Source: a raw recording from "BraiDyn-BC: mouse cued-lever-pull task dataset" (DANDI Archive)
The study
The collection relates cortex-wide calcium activity to movement and behavioural change as 25 mice learn, over 15 sessions, to pull a lever for water after a tone. The same mice were also imaged at rest and, after training, under anaesthesia during sensory stimulation.

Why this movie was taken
It is one of the anaesthetised sensory-stimulation recordings, not chosen for its content. A head-fixed female VGluT1-Cre::Ai162 mouse, 221 days old, expresses GCaMP6s in excitatory neurons; wide-field imaging through the intact skull reports population activity, not single cells. Olfactory bulbs are at top, visual cortex at bottom, left hemisphere on the left. Left panel: blue-excited fluorescence, fixed contrast. Right panel: blue minus violet dF/F against each pixel's 25th percentile in this clip, from -4.7% (black) to +23.7% (white); brighter means more active, and some blood-flow signal may remain on vessels. Stimuli: flashing light to the left eye 3.9-4.9, 29.1-30.1 and 55.3-56.3 s; white noise 12.3-13.3 and 37.5-38.5 s; right whisker pad vibration 20.8-21.8 and 47.2-48.2 s. The 199 frames cover 0-59.4 s of a longer session, about 0.3 s apart, each averaging 9 raw frames, so faster changes are blurred. Bleaching was not corrected. Spatial scale not recorded; no behavioural video.

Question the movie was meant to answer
Does cortical activity change with each type of stimulus, where and when, and what activity occurs outside the stimuli?

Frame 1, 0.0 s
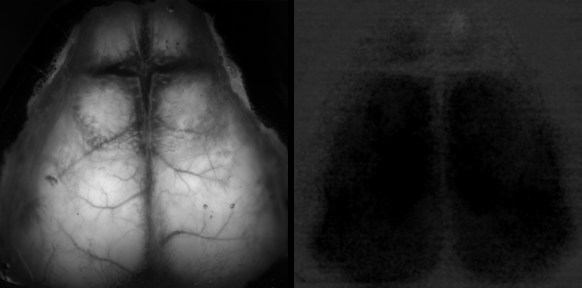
The dorsal cortex of this anaesthetised mouse is in a quiet phase, with excitatory neurons across both hemispheres less active than their usual low level in this clip. The dF/F map falls below each pixel's 25th percentile from frontal to visual cortex, while the olfactory bulbs and midline stay near baseline. The retrosplenial region beside the posterior midline is slightly less depressed. Because the dip is broad and bilateral, it probably reflects a shared silent period, the "down state" known from other anaesthetised cortex, when recurrent excitation collapses and neurons hyperpolarise together; one frame cannot exclude residual blood-flow signal or slow drift.

GCaMP6s brightens when spiking and synaptic input raise calcium in glutamatergic neurons, and decays over roughly a second, so each pixel sums many cells and their neuropil, weighted toward upper layers. The raw fluorescence shows indicator throughout the cortex and bulbs, with the sagittal sinus and surface veins dark because haemoglobin absorbs light.

Sensory pathways relay through thalamus to separate areas. The left-eye flash should mainly drive right visual cortex, right whisker vibration left barrel cortex, and noise the auditory cortex at the lateral edges. The test is whether these local responses stand out from spontaneous, cortex-wide activity. No stimulus has yet been given.

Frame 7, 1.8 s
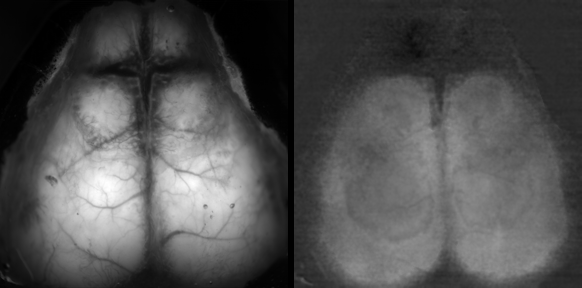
The cortex leaves its silent period in a spontaneous, bilateral wave of excitation, with no listed stimulus until 3.9 s. Excitatory neurons stay quiet through 0.9 s. By 1.2 s, GCaMP6s signal rises in visual cortex of both hemispheres and along the retrosplenial midline; by 1.5 s these lead while frontal and lateral areas are still climbing, and by 1.8 s almost the whole dorsal cortex is active. Anterolateral cortex of both hemispheres is slowest to catch up, reaching only about 40% of its eventual level by 1.8 s.

This abrupt switch strengthens the down-state reading: recurrent excitation has probably reignited posteriorly and recruited neighbouring areas through corticocortical and thalamic loops, with callosal or shared subcortical input keeping the hemispheres together. The back-to-front order could also reflect areas crossing threshold at different times rather than true conduction. Residual blood-flow signal is unlikely to explain so fast a rise, since haemodynamic changes usually lag neurons by a second or so. The olfactory bulbs do not join, so the event is largely cortical. Any flash response must be separated from waves like this, which already involve visual cortex.

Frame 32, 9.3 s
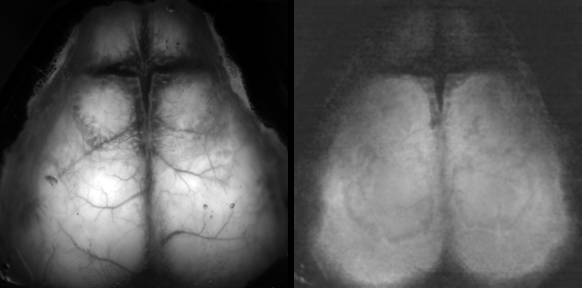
The left-eye flash (3.9-4.9 s) drives right visual cortex and appears to restart a wave while the front of the cortex is still firing. The first wave outlasts its posterior start: by 3.0 s visual and retrosplenial neurons have quieted while frontal, anterolateral and patches of somatosensory cortex stay active, and by 3.9 s visual cortex on both sides is near baseline.

By 4.2 s, the first sample after light onset to respond, right visual cortex has climbed about 5% and left about 2.5%, as an oval patch where a left-eye response is expected. By 4.5 s the rest of the posterior cortex is rising on both sides, and by 5.4 s both hemispheres are strongly active. The one-sided start separates this from the nearly symmetric wave at 1.2 s; the spread is probably recurrent, although the next spontaneous wave could also have been due. At 6.9 s small visual foci persist bilaterally, larger on the right, as the rest quiets.

By 8.1 s most areas are below baseline again, probably because adaptation and inhibition ended the recurrent firing. Without a new stimulus, a posterior-led wave starts at 8.4 s and fills the cortex by 9.3 s. The right olfactory bulb's weak signal outlasts the flash-time wave, suggesting partly independent activity.

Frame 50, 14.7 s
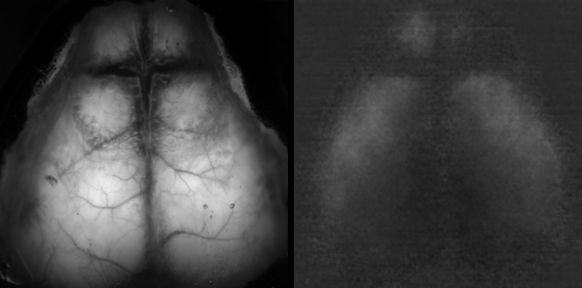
The cortex runs another full cycle, and the white noise (12.3-13.3 s) arrives after a wave has already begun. The 9.3 s wave retreats forward: by 10.2 s frontal and lateral neurons dominate as right visual cortex quiets, and by 11.1 s mainly frontal-anterolateral cortex remains active, with a faint left visual remnant. A new bilateral, posterior-led wave begins at 11.4 s, about 3 s after the previous start and before the noise.

At 12.9 s the wave is stronger than at 9.3 s, especially along both posterolateral margins. These margins were already climbing steeply from 11.4 s, so their brightness is not a sign of auditory drive. Visual and frontal cortex do surge again at 12.6 s, just after sound onset. In isoflurane-anaesthetised mice sound can evoke bursts in visual cortex [PMC3504086], but one trial on top of a rising wave cannot show that here. Activity again withdraws frontally by 13.8 s, and by 14.7 s medial and posterior neurons fall below baseline, probably as adaptation ends recurrent firing.

The left olfactory bulb now carries the stronger signal and stays active into this silence, whereas the right led after the flash. The balance between the bulbs shifts within seconds, supporting independent bulb activity.

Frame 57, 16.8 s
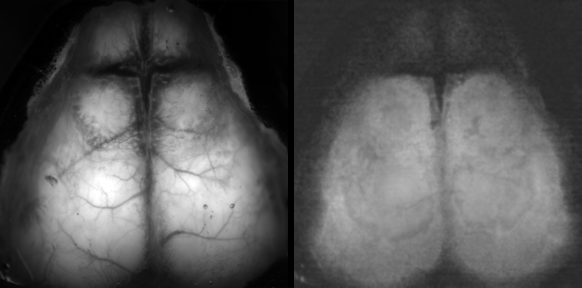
The cortex completes its silent period and reignites without a stimulus, more than 2 s after the noise ended and 4 s before the first whisker vibration. Frontal and anterolateral neurons, the last still active, fade through 15.3 s, and the parietal and somatosensory cortex on both sides falls furthest below baseline by 15.6 s. At that moment weak paired foci already appear in posteromedial cortex, near the retrosplenial-visual border. By 16.2 s activity is strongest posteriorly and along the midline, and by 16.8 s nearly the whole dorsal cortex is active.

This repeated posterior start supports a preferred initiation zone, probably where excitability recovers first after adaptation; shared thalamic drive could also trigger both hemispheres. The posterolateral margins brighten here too, without sound, weakening any link between the noise and their activity at 12.9 s.

The left olfactory bulb's activity declines through the cortical silence, then holds a weak, steady level while the cortex ignites, so it does not follow the cortical switch and again suggests a separate rhythm.

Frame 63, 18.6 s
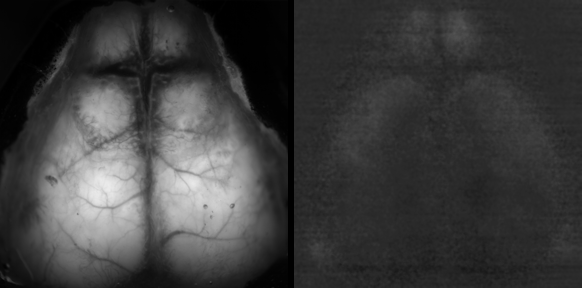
The cortex shuts down again without any stimulus, with the whisker vibration still 2 s away. Excitatory activity peaks at 17.1 s across nearly the whole dorsal cortex, then visual, retrosplenial and parietal areas weaken first. By 17.7 s frontal and anterolateral neurons clearly lead, and by 18.6 s only a faint anterolateral rim and tiny posterolateral foci remain above an otherwise near-baseline cortex. This repeats the forward withdrawal of earlier waves, but faster than after the noise.

Most of the fall takes about a second, close to the decay of GCaMP6s itself, so spiking probably stopped earlier and more abruptly than the fading signal suggests. Adaptation and inhibition could end recurrent firing this way; anterolateral neurons may simply fire longer, without a wave travelling forward.

The right olfactory bulb strengthens from 17.4 s as the cortex declines and stays active at 18.6 s, so the left-sided persistence I described is not a fixed bias. Bulb activity again outlasts the cortical wave, which fits either a separate rhythm or a delayed coupling to the cortical cycle.

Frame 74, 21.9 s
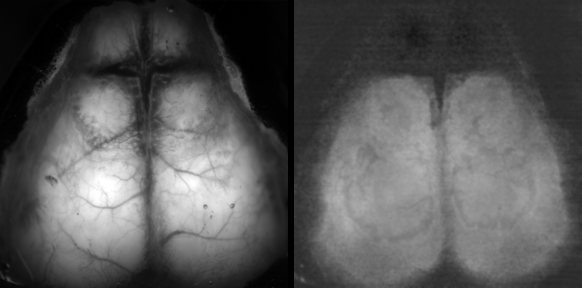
The right whisker vibration (20.8-21.8 s) meets a deeply silent cortex, and excitatory neurons switch on almost everywhere, with the left hemisphere slightly ahead. After 18.6 s the silence deepens for about two seconds, most strongly in paramedian parietal and somatosensory cortex, with no sign of ignition at 20.7 s. At 21.0 s the first rise is widespread but lopsided: left lateral somatosensory cortex, around the barrel field, gains about 3% against 1.4% on the right, and left medial frontal cortex also leads a little. By 21.3 s both hemispheres are active from frontal to visual cortex, and by 21.9 s the signal is much stronger.

This fits a contralateral whisker input: the wave starts within about half a second of vibration onset, on the expected side, and lacks the posterior lead of earlier spontaneous waves. Thalamic input probably tipped a network recovered from adaptation into a shared "up state". The local lead is small and lasts about one sample before the wave swamps it, and the next wave was due, so one trial is suggestive only.

The bulbs fade during the silence, the left dipping below baseline by 20.7 s, so their decline does not require cortical ignition.

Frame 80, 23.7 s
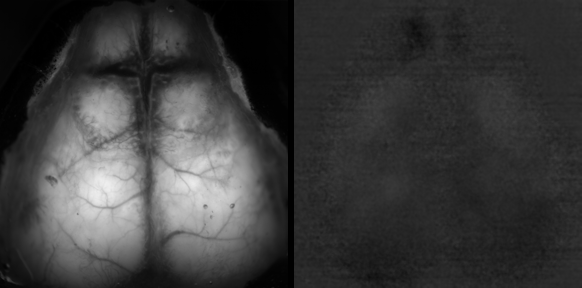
The cortex ends the wave that began during whisker vibration and returns to silence within about a second and a half. Excitatory signal peaks across both hemispheres at 22.2 s, just after the 21.8 s offset, probably because GCaMP6s lags firing. Visual and retrosplenial neurons then fade first; by 23.1 s only weak frontal, lateral and parietal activity is left, and by 23.7 s faint anterolateral patches remain while the posterior cortex is at or below baseline.

This is the shutdown order of the spontaneous waves, so even if vibration triggered the onset, the network's own adaptation and inhibition probably set how it ended.

A small parietal-somatosensory focus lingers longest on the left, opposite the vibrated whiskers. It could be a sensory remnant, but it seems medial for barrel cortex and has a weaker right counterpart, so it is not clear evidence of one.

The left olfactory bulb stays below baseline throughout, most deeply near 23.4 s, again out of step with the cortex.

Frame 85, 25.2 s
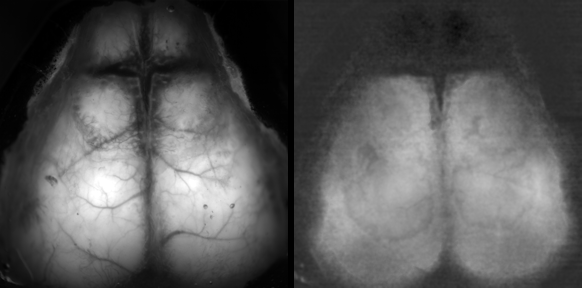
The cortex reignites after only a brief silence, more than 2 s after the vibration ended and with no new stimulus. Excitatory neurons reach their low at 24.0 s. By 24.3 s weak activity appears in both posterolateral cortices and in medial frontal cortex beside the midline, and by 24.6 s the medial and posterior cortex is active while anterolateral cortex still lags. It fills in by 25.2 s, when parietal and posterolateral areas are strongest.

These separated, mirrored starts loosen my idea of one preferred posteromedial initiation zone; shared thalamic drive or long-range and callosal connections probably let several excitable regions ignite almost together. Anterolateral neurons join late here, as they quiet late in earlier waves, so they probably run at a delayed phase rather than simply firing longer.

The posterolateral margins again brighten without sound. The left bulb recovers from its 24.0 s low while the right dips, so the two bulbs do not follow the cortical wave together.

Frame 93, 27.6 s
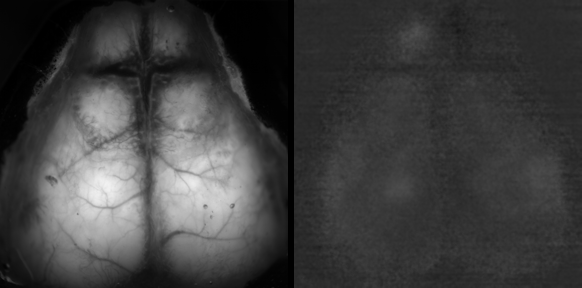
The cortex completes a spontaneous wave and falls silent, but along a different path from earlier ones. At 25.5 s excitatory neurons in parietal and posterolateral cortex of both hemispheres lead while visual cortex lags; by 26.1 s frontal, lateral and visual areas have largely caught up. Activity then fades across nearly the whole cortex together, reaching near baseline by 27.3 s, without the clear frontal-anterolateral persistence seen before. Recruitment and shutdown order therefore vary from cycle to cycle, probably with each area's recovery from adaptation and with shared thalamic drive.

The small left parietal-somatosensory focus again outlasts the wave, along with a weak right posterolateral patch. Because no vibration preceded this wave's onset by less than 2 s, the focus at 23.7 s was probably a locally persistent network, not a sensory remnant.

The left olfactory bulb activates by 27.6 s as the cortex quiets, while the right is still recovering from its dip. The coming flash at 29.1 s may meet a quiet cortex.

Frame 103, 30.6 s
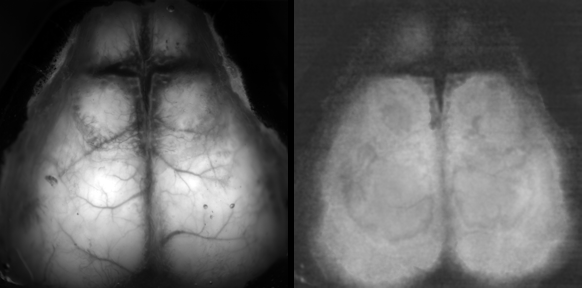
The left-eye flash (29.1-30.1 s) catches the cortex in deep silence, and right visual cortex answers first, followed within 0.6 s by a bilateral wave. Excitatory neurons sink steadily from 27.6 s, most in paramedian parietal-somatosensory cortex. At 29.4 s right visual cortex rises to about 2.4% above baseline as a compact patch while left visual cortex is still below it; weak paired frontal foci appear at the same moment. By 29.7 s visual cortex is active on both sides, still more on the right, with frontal-anterolateral and midline areas, while the parietal-somatosensory core lags. That core is filling by 30.0 s, and by 30.6 s nearly the whole dorsal cortex is strongly active.

This repeats the right-sided start at 4.2 s and is what left-eye input through the crossed visual pathway should produce, so light probably drove the first step. Input then probably tipped a recovered network into an up state. That a spontaneous wave was due, and that the frontal foci are nearly as early, leave the cause of the global wave less certain than the local response. The core, most silenced beforehand, may simply recover last.

Frontal-anterolateral neurons join early here, so the delayed phase I proposed is not fixed. The left bulb stays active through the silence.

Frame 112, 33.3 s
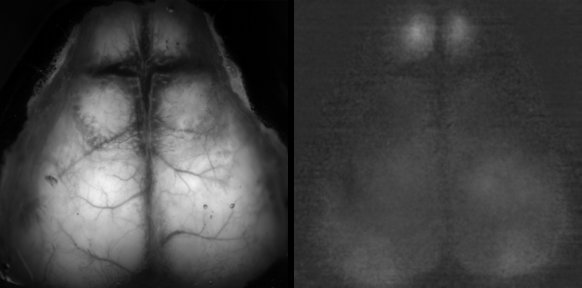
The wave that followed the flash is not a brief response: excitatory neurons keep building until about 31.8 s, more than 1.5 s after light offset, then shut down within roughly 1.5 s. Right lateral somatosensory cortex pulls ahead from 30.6 s and reaches about 21% against 15% on the left, though it was also the strongest region in the spontaneous wave at 25.8 s, so it needs no whisker or light input. Visual cortex reaches about 21% on both sides, well above any earlier wave, with bright lateral patches in each hemisphere. Late recurrent amplification explains this better than direct light drive, because the early right visual lead has by then evened out.

Shutdown reverses the usual forward withdrawal. Frontal and anterolateral neurons are near baseline by 33.0 s, while right parietal-somatosensory cortex and paired visual foci of nearly equal strength still fade at 33.3 s. Lingering visual foci also followed the first flash, so light may prolong visual activity, though a faint left remnant appeared without it at 11.1 s.

Both olfactory bulbs climb from 31.2 s, during the cortical peak, and remain strong as the cortex quiets. Their rise therefore does not require cortical silence, which favours a separate or phase-shifted rhythm.

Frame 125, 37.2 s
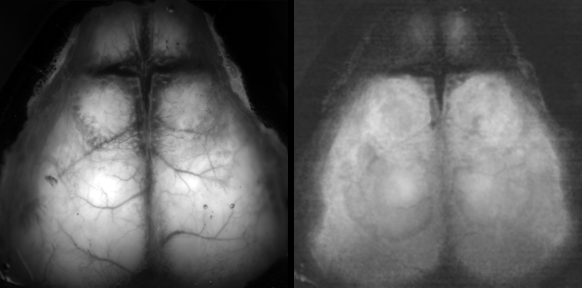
The cortex falls silent and then reignites spontaneously, about 5 s after the flash ended and before the noise at 37.5 s. The right parietal-somatosensory focus holds out last, fading by 34.5 s, when excitatory neurons are below baseline throughout. From 34.8 s weak activity appears posteromedially; by 35.4 s both visual cortices and a midline strip reaching toward frontal cortex are active while anterolateral cortex is still silent, and by 36.0 s nearly everything has joined.

This start without light spreads from the midline side and is nearly equal left and right, unlike the compact right visual start at 29.4 s. The contrast supports a light-driven first step there. Here the posterior and medial areas probably recover excitability first or share thalamic drive.

Activity then shifts forward, and paired medial parietal foci intensify, more on the left, consistent with a strongly recurrent local network there. At 37.2 s, before the noise, a second surge has already begun: left parietal and lateral somatosensory cortex rise sharply and visual cortex stops falling. Any auditory response will therefore be hard to isolate.

Both bulbs stay active through the silence; the left eases slightly as the cortex ignites and the right holds steady.

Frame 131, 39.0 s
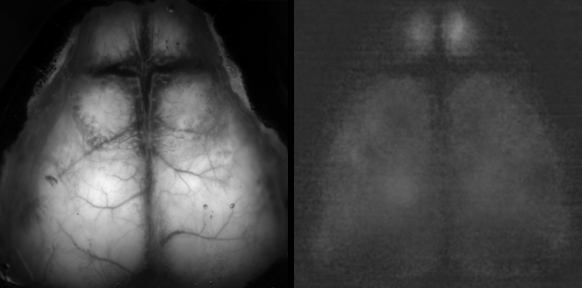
A second surge, already under way before the white noise (37.5-38.5 s), peaks during the sound and then collapses while it is still on. Excitatory neurons continue to strengthen almost everywhere at 37.5 s, including visual cortex; by 37.8 s frontal, lateral and medial parietal cortex are strongest as visual cortex levels off. Because the rise began at 37.2 s and shows no distinct auditory focus at the lateral margins, the noise need not have caused it. Waves without stimuli also surge twice, as at 25.8 s.

From 38.1 s both hemispheres decline together, nearing baseline by 39.0 s. Continued noise therefore did not sustain the up state, probably because adaptation and inhibition outweighed any auditory drive.

The left medial parietal focus again fades last, now without vibration, supporting a locally persistent network. The right bulb begins to strengthen at 37.5 s, at the cortical peak, and is strongest around 38.1-38.7 s as the cortex falls, with a smaller rise on the left. The bulbs thus neither mirror nor simply oppose the cortical wave.

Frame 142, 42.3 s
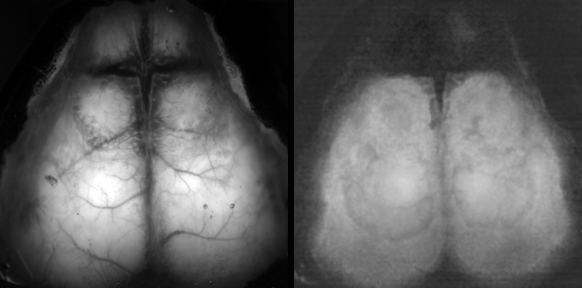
The cortex falls silent after the noise, then reignites without a stimulus from two mirrored medial parietal foci, more than 2 s after the sound ended. Excitatory neurons drop below baseline by 40.2 s; by 40.8 s the foci rise while surrounding cortex is still at its low. At 41.1 s they are stronger but little wider, with visual and posterolateral cortex still silent. By 41.7 s nearly the whole dorsal cortex is active, and it strengthens to 42.3 s with the foci still brightest.

This looks like local build-up followed by rapid network-wide recruitment, rather than slow spread. Strong local recurrence probably makes these neurons both first to fire and, on the left, last to stop, with callosal or shared thalamic drive pairing the sides. Medial parietal cortex is therefore one of several initiation zones, and does not always recover last, as I suggested at 30.6 s.

Both bulbs decline steadily from about 39 s, through the silence and before the cortex ignites. The left falls below baseline by 41.7 s and the right keeps a weak signal, so their decline is not a consequence of cortical ignition.

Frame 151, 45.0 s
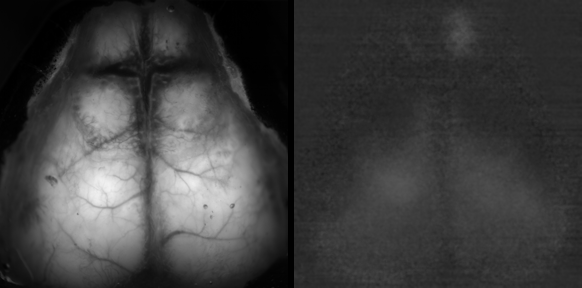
The spontaneous wave keeps building around its starting points, then shuts down from the front backward. Excitatory neurons strengthen almost everywhere through 42.6 s, with visual cortex lagging. By 43.2 s visual cortex has joined, and the left medial parietal focus nears the top of the display range, outdoing its right partner. Frontal and anterolateral neurons have clearly dropped by 43.8 s, while parietal, midline and posterior areas stay active. At 45.0 s only faint parietal remnants stand out in a near-baseline cortex.

The foci that ignited this wave therefore also outlast it, on both sides, which fits strong local recurrence; slow GCaMP6s decay from a higher peak could add to the persistence. Because no stimulus occurred, the long build-up and front-first shutdown after the 29.1 s flash need not have been due to light.

The right olfactory bulb strengthens by 43.2 s, at the cortical peak, and persists as the cortex quiets while the left stays weak, again favouring a partly independent rhythm in each bulb.

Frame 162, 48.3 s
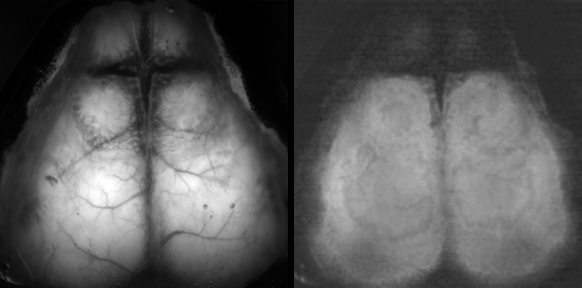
Right whisker vibration (47.2-48.2 s) again meets a silent cortex and is followed within about half a second by bilateral excitation that starts slightly earlier on the left. The left medial parietal focus holds out until 46.2 s, then excitatory neurons sink to their lowest by 46.8-47.1 s, with no sign of ignition. At 47.4 s left lateral somatosensory cortex rises about 3% against 2% on the right, together with frontal cortex. By 47.7 s both hemispheres are active from frontal to posterior cortex, and by 48.3 s strongly so, with the left lateral margin brightest.

This repeats the 20.8 s trial in timing and side, strengthening the idea that whisker input through thalamus reaches left barrel cortex and tips a recovered network into an up state. The medial parietal foci do not lead, and visual cortex lags, unlike many spontaneous waves. The left lead is small, however, and a larger left surge arose without vibration at 37.2 s, so two trials cannot exclude coincidence.

Both bulbs are only weakly active through the silence, lowest near 47.1 s, and strengthen slightly from 48.0 s as the cortical wave grows.

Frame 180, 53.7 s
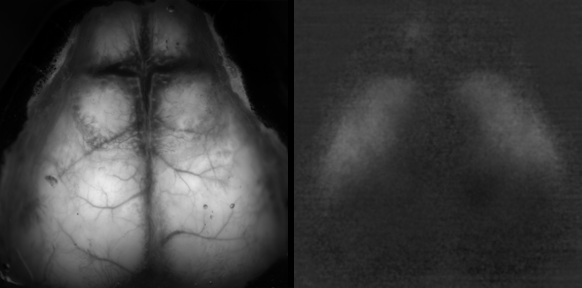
The cortex withdraws forward after the vibration, then reignites before the front has fallen silent. By 49.2 s visual and retrosplenial neurons are fading while frontal-anterolateral cortex stays strong. Left lateral somatosensory cortex also stays active, about 8% against 3% on the right at 50.1 s, the largest left excess there so far. That is the side expected for right whiskers, so the vibration may have biased which neurons kept firing.

From 49.5 s a small focus strengthens in left lateral visual cortex as its surroundings fade, with a weaker spot on the right. Both look like local activity of their own, yet the next wave does not start there: at 50.4 s the first broad rise is in lateral somatosensory and parietal cortex of both hemispheres, and by 50.7 s visual and midline cortex join strongly. Adaptation and recovery therefore seem to run regionally, letting posterior cortex restart while the front is still firing.

With no light since 30.1 s, these left-dominant foci show that lateral visual patches can persist on their own. The following spontaneous wave also ends anterolaterally, more evenly, by 52.8 s. At 53.7 s that band is faint and the rest is near or below baseline; a small left bulb focus persists.

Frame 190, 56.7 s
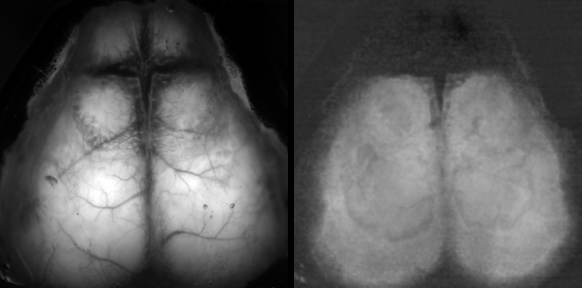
The left-eye flash (55.3-56.3 s) again meets a deeply silent cortex, and right visual cortex fires first, before any other area. The anterolateral remnant fades by 54.6 s, and posterior and parietal areas are at their lowest at 55.2 s. At 55.5 s right visual cortex has climbed to just above baseline as a compact patch while left visual cortex is still about 2% below it and the parietal cortex is silent. By 55.8 s both visual cortices lead, the right brighter and more sharply bounded, with a weaker strip beside the midline. Most of the dorsal cortex joins by 56.1 s and strengthens to 56.7 s.

All three left-eye flashes have now been answered within half a second by a right-first visual rise, unlike the nearly symmetric spontaneous start at 35.4 s. Light therefore very probably drives right visual cortex, through visual thalamus, and probably tips a recovered network into the wave. Both flashes and both vibrations given in silence were followed by rapid waves, though these silences had already lasted as long as, or longer than, those that ended spontaneously.

The right bulb falls below baseline from 54.6 s, before both flash and ignition, and stays there; the left dips below it more briefly and less deeply.

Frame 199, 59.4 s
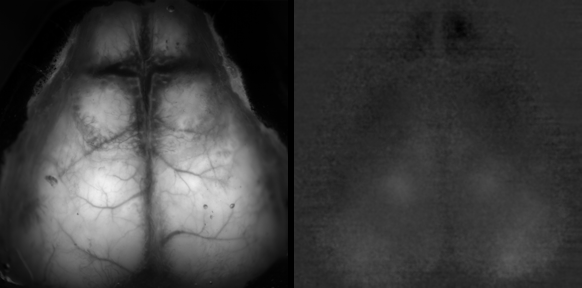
The wave that followed the flash keeps building for more than a second after light offset (56.3 s), then collapses from the front backward. Excitatory neurons peak around 57.6 s, most strongly in right lateral visual cortex, with a weaker left counterpart and a strong left medial parietal focus. Frontal-anterolateral neurons are already falling by 58.2 s. By 59.4 s only the paired parietal foci and paired visual remnants, the right one stronger, stand out faintly.

The right visual lead lasts through this whole wave, and lingering foci were also larger on the right after the first flash; after the second the two sides faded almost equally. The foci without light at 50.1 s were larger on the left. The early right-first response to light is therefore consistent, whereas the late right bias is not, and recurrent excitation probably decides how far the sensory bias is carried. The parietal persistence and front-first shutdown also occurred spontaneously, so they probably belong to the network. Three trials remain few, and noise has shown no distinct auditory response.

The right bulb stays below baseline and the left dips again by 58.5 s, so cortical quieting does not always accompany bulb activation.

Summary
This anaesthetised cortex behaves as a strongly coupled excitable network. Recurrent excitation, probably with thalamic and callosal input, switches glutamatergic neurons on across both hemispheres; adaptation and inhibition then probably silence them. GCaMP6s shows about 13 such waves in 59.4 s, 3-6 s apart, from deep silence (0.0 s) to near-global activity (30.6, 42.3 s).

Eight waves began without a stimulus (1.2, 8.4, 11.4, 15.9, 24.3, 35.1, 40.8, 50.4 s), often in visual and midline cortex but once from paired medial parietal foci and once in lateral somatosensory cortex. Shifting, mirrored starts are also known from anaesthetised rats [PMC7835516]. Early waves usually withdrew forward, leaving frontal-anterolateral neurons last (18.6 s). Later long-building waves, peaking near 31.8, 43.2 and 57.6 s, instead quieted frontally first, leaving parietal or visual remnants (59.4 s). Starting place and shutdown order therefore varied, probably with each area's recovery.

Two vibrations (20.8, 47.2 s) and two flashes (29.1, 55.3 s) met silence; the first flash met a quiet visual cortex with the front still active. A wave or renewed rise followed all five within about 0.6 s. Both noises met waves that were already rising. The olfactory bulbs followed a partly separate rhythm.

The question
Yes for flash, probably for vibration, not shown for noise. Every left-eye flash is answered first by right visual cortex (4.2, 29.4, 55.5 s), with the three largest right-over-left visual jumps in the clip, and the rest of the cortex follows. Two other anaesthetised mice of this collection show the same right visual rise after four of five flashes. Vibration is followed by a small, brief lead of left lateral somatosensory cortex (21.0, 47.4 s) before the bilateral wave; a larger left surge at 37.2 s had no stimulus. In other work, evoked slow waves also start in the stimulated area and are reliable about 2 s after the last wave [PMC9722264].

Noise adds no distinct auditory focus at 12.9 or 37.5 s; the second surge began at 37.2 s, before the sound, and auditory cortex lies at the edge of view. Spontaneous activity is clear: bilateral waves recur every few seconds. Sliding the five flashes and vibrations along the clip matches all five to wave starts in under 1% of positions, so triggering is likely, but some waves were due anyway and two or three trials per stimulus are few.

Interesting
1. Paired medial parietal foci start one wave (40.8 s), remain brightest at 42.3 s, and outlast several, especially on the left (59.4 s). They could be strongly recurrent hubs. Their recurrence is clear, the cause uncertain; brighter indicator expression or optics might contribute. Align many waves, map expression, record spikes there, and silence one focus.

2. The olfactory bulbs strengthen in cortical silence (left, 28.8 s) but also near cortical peaks (31.2, 43.2 s), and left and right differ. Each may follow its own slow rhythm, perhaps linked to breathing or nasal airflow. I am fairly confident of partial independence, but not its source; blood flow could contribute. Record respiration and bulb potentials, and block one nostril.

3. The flash response is local for only about one sample (0.3 s) before the wave spreads, and visual cortex then peaks more than a second after light offset (31.8, 57.6 s), higher than in any wave without light. The late peak is right-biased after the third flash but even after the second. Recurrent networks may amplify a brief sensory input. Confidence is high for the early right lead, low to moderate for the late peak. Compare many flashes to each eye, and sham times, matched for preceding silence.

